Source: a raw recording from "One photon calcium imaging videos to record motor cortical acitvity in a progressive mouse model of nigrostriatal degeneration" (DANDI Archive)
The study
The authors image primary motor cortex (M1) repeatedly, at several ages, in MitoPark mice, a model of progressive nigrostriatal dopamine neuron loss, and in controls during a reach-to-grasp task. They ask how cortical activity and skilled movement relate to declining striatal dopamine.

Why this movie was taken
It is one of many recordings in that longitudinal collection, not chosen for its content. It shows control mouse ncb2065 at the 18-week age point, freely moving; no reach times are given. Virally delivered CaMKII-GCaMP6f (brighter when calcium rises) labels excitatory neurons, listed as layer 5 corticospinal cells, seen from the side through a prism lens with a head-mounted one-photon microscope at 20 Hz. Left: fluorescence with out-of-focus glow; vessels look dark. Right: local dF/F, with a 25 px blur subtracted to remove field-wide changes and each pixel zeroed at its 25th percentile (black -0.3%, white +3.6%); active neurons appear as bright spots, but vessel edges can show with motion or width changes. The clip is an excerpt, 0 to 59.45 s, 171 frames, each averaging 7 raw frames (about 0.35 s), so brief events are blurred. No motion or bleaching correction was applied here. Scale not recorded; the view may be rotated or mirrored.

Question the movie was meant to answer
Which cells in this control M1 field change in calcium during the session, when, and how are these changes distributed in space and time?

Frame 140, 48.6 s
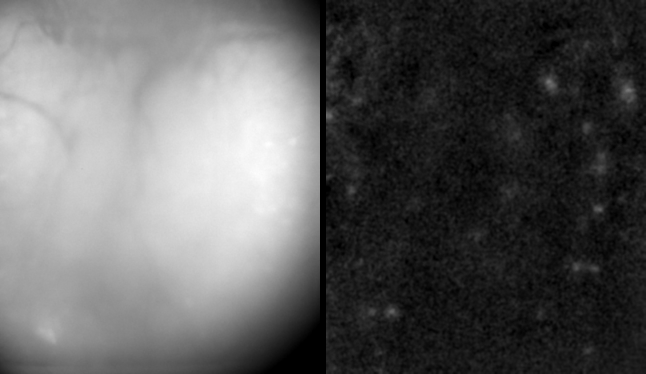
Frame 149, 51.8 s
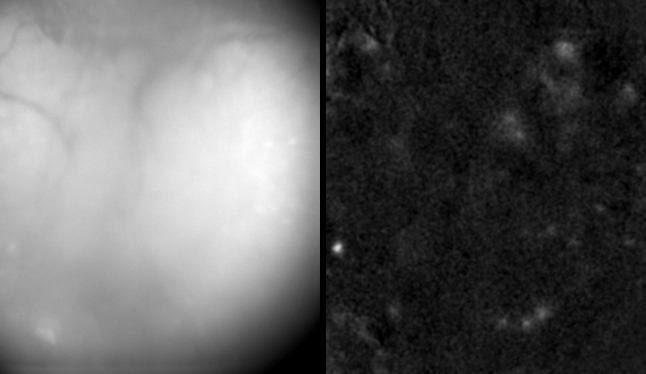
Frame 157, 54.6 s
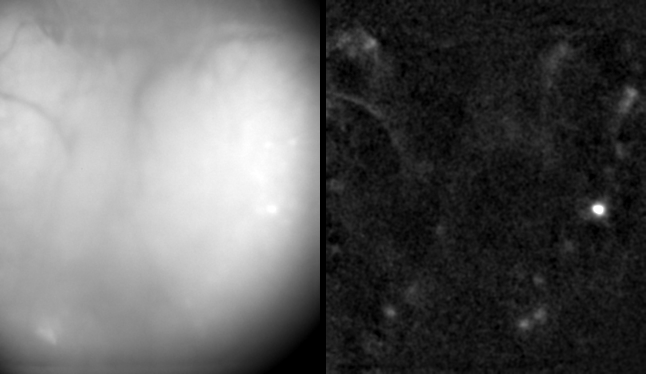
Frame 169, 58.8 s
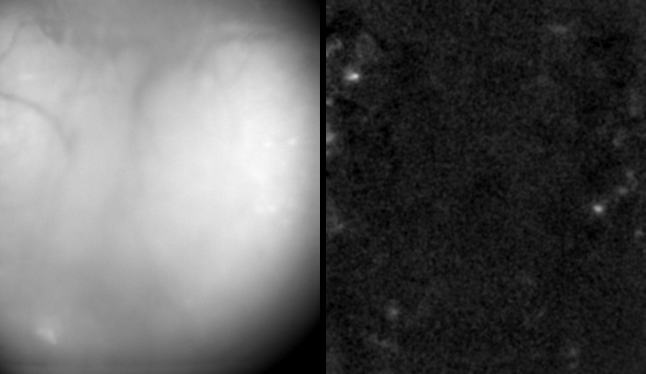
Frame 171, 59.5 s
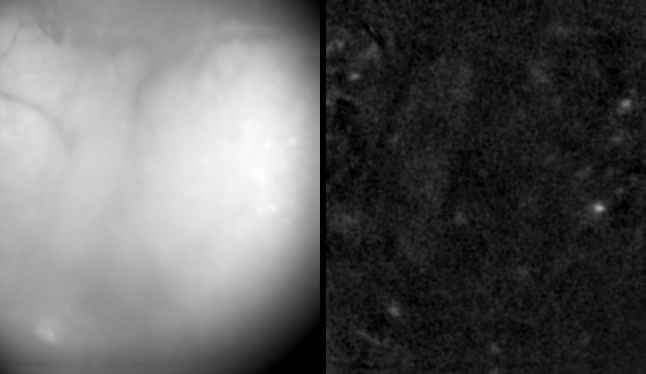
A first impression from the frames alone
Beaded chains beside the dominant cell take two different routes, so some could be its dendrites. Seen: at 54.2 s a string of small spots leads from near the cell up along the margin. At 58.8 s beads again lead away from the cell, but at a shallower angle and at apparently different positions, so the later chain may not be the earlier one returning as the notes assumed. The chain's strength does not follow the cell's: it is nearly gone at 54.6 s with the cell at its brightest, and visible at 58.8 s with the cell weak. Known: a side view through a prism can place apical dendrites in the image plane, and dendritic calcium can partly uncouple from the soma. Inference: branch-specific dendritic calcium, or else two different rows of small neurons. One-photon scatter makes the dendrite reading tentative.

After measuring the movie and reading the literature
Two rows of spots near a bright neuron
Beside one strongly active motor-cortex neuron, two rows of small calcium spots lit up some five seconds apart along different paths, but the movie cannot show whether either row is a branch of that neuron, a branch of another neuron, or simply neighbouring cells.

No test here can show what the rows are: that needs a structural image and 20 Hz data. The claim rests on one cell with two bouts in one clip, and the full first row appeared in 1 of 2.

The observation itself holds. One to two frames into the cell's second bout, three spots leading up the margin brighten (frames 151-153), then mostly fade within about two seconds while the cell stays on a plateau. Some five seconds later a weaker row appears at different positions. The first row survives in plain dF/F with no blur subtraction, so that processing did not create it. The second is only 2.5-3 times frame noise there, and its link to the cell is at noise. Motion is at most 0.32 px. Averaging seven raw frames cannot make spots but can make a sequence look simultaneous, so the one-frame lead of the middle bead is not timing evidence. Side-view projection can line up cells at different depths, and the 60 s excerpt leaves only two bouts to compare.

Within each row the spots tend to act together (r = 0.35 and 0.56 before frame 149). This went against my first view that the second row is independent units, which I withdraw. In frames 154-155 the bridge between cell and first row is stronger than round spots predict, which favours a neurite. Against its being this cell's neurite: two of three beads do not correlate with the cell beyond chance, two blip without it at frame 118, the far bead is brightest, and the bridge position has an unrelated slow signal. Frames 152-156 were also busy across the field, so shared network activity is enough to explain co-activity.

Other movies caution against reading a line as a dendrite: a MitoPark movie holds a neat row of three units with separate events. With field-wide timing preserved, synchronous triples exceed chance in 1 of 5 other movies, with one borderline. The same mouse at 16 weeks could not be aligned well enough at this margin to decide.

The nearest paper I opened (PMC6974354) finds that many somatic events fail to spread into dendrites in visual cortex, so a dendrite silent in one bout would be ordinary. The source preprint, searched by keyword, shows no dendritic analysis.

Verdict: two real, different rows. For the first: neighbouring neurons about 40%, this cell's dendrite 30%, another neuron's neurite 25%, artefact 5%. Branch-specific dendritic calcium is neither shown nor excluded.

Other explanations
1. Row 1 is a dendrite of the dominant cell (about 30%). FOR: bridge residual beyond round spots in frames 154-155; onset 1-2 frames after the cell's second bout starts; cell-(186,291) r = 0.42 before frame 149, above all shifts. AGAINST: (151,294) r = 0.18, p = 0.17 and (176,297) r = 0.16, p = 0.14; absent in 1 of 2 bouts apart from one bead; silent on most of the plateau; far bead brightest; blip without the cell at frame 118; the bridge is no stronger than predicted in frame 152, when the beads are already bright, and its position carries a separate slow signal from about frame 75.
2. Row 1 is a neurite of another neuron (about 25%). FOR: coupling within the row, blip without the cell. AGAINST: blob-like spots, bridge at the cell.
3. Vessel, motion, halo or processing (about 5%). AGAINST: sub-pixel shifts, no vessel trough, present without blur subtraction.
4. Row 2 as the cell's dendrite (about 15%). FOR: (191,297) correlates with the cell (r = 0.32, above all shifts) and is active in frames 126-130. AGAINST: that activity starts before the cell crosses threshold at frame 129; (176,305) r = -0.04; bridge near noise.
5. A wave moving up the margin to (103,300). AGAINST: gap with no excess beyond (151,294); (93,306) fires alone at frames 29-30.

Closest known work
Nearest opened: PMC6974354, two-photon soma, trunk and tuft imaging of layer 5 cells in awake mouse V1. Same: whether dendrite and soma calcium agree. It reports that at least 40% of somatic transients attenuate along the trunk and distal dendrites, almost all distal events appear proximally, and branch-specific tuft events are under 3%. Differs: V1, two-photon, known morphology. Left as new: only the freely moving M1 setting and only if the row is a dendrite, which is not shown.
PMC13252005 (opened by keyword): same dataset, no dendrite analysis found.
PMC13537764 (abstract only): tuft vs soma encoding in frontal layer 5 cells.
PMC12318034 (abstract only): two-photon miniscope imaging of dendrites in freely behaving animals.

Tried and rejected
Tests needed but not possible here: a structural stack showing continuity; motion-corrected 20 Hz data; the rest of the session. Tests run: plain dF/F without blur subtraction, round-spot fit, circular-shift correlations, position-permutation null, 16-week alignment.
Results against me: my earlier independence reading of row 2 fails (r = 0.56 within the row; (191,297) also correlates with the cell); the time-shift null in a check overstated other movies (2 of 5 became 1 of 5). The main-clip triple that includes row 1 uses two beads and a point on the cell, (211,275), not the far bead. Frame 118 was not an unusual frame field-wide (6 of 142 sites active, the median), but frames 152, 153 and 156 were busy (11-13 sites; 95th percentile 13), so shared network activity could explain row 1's synchrony. Counting elongated blobs was uninformative: it merges cells and picks up vessels.

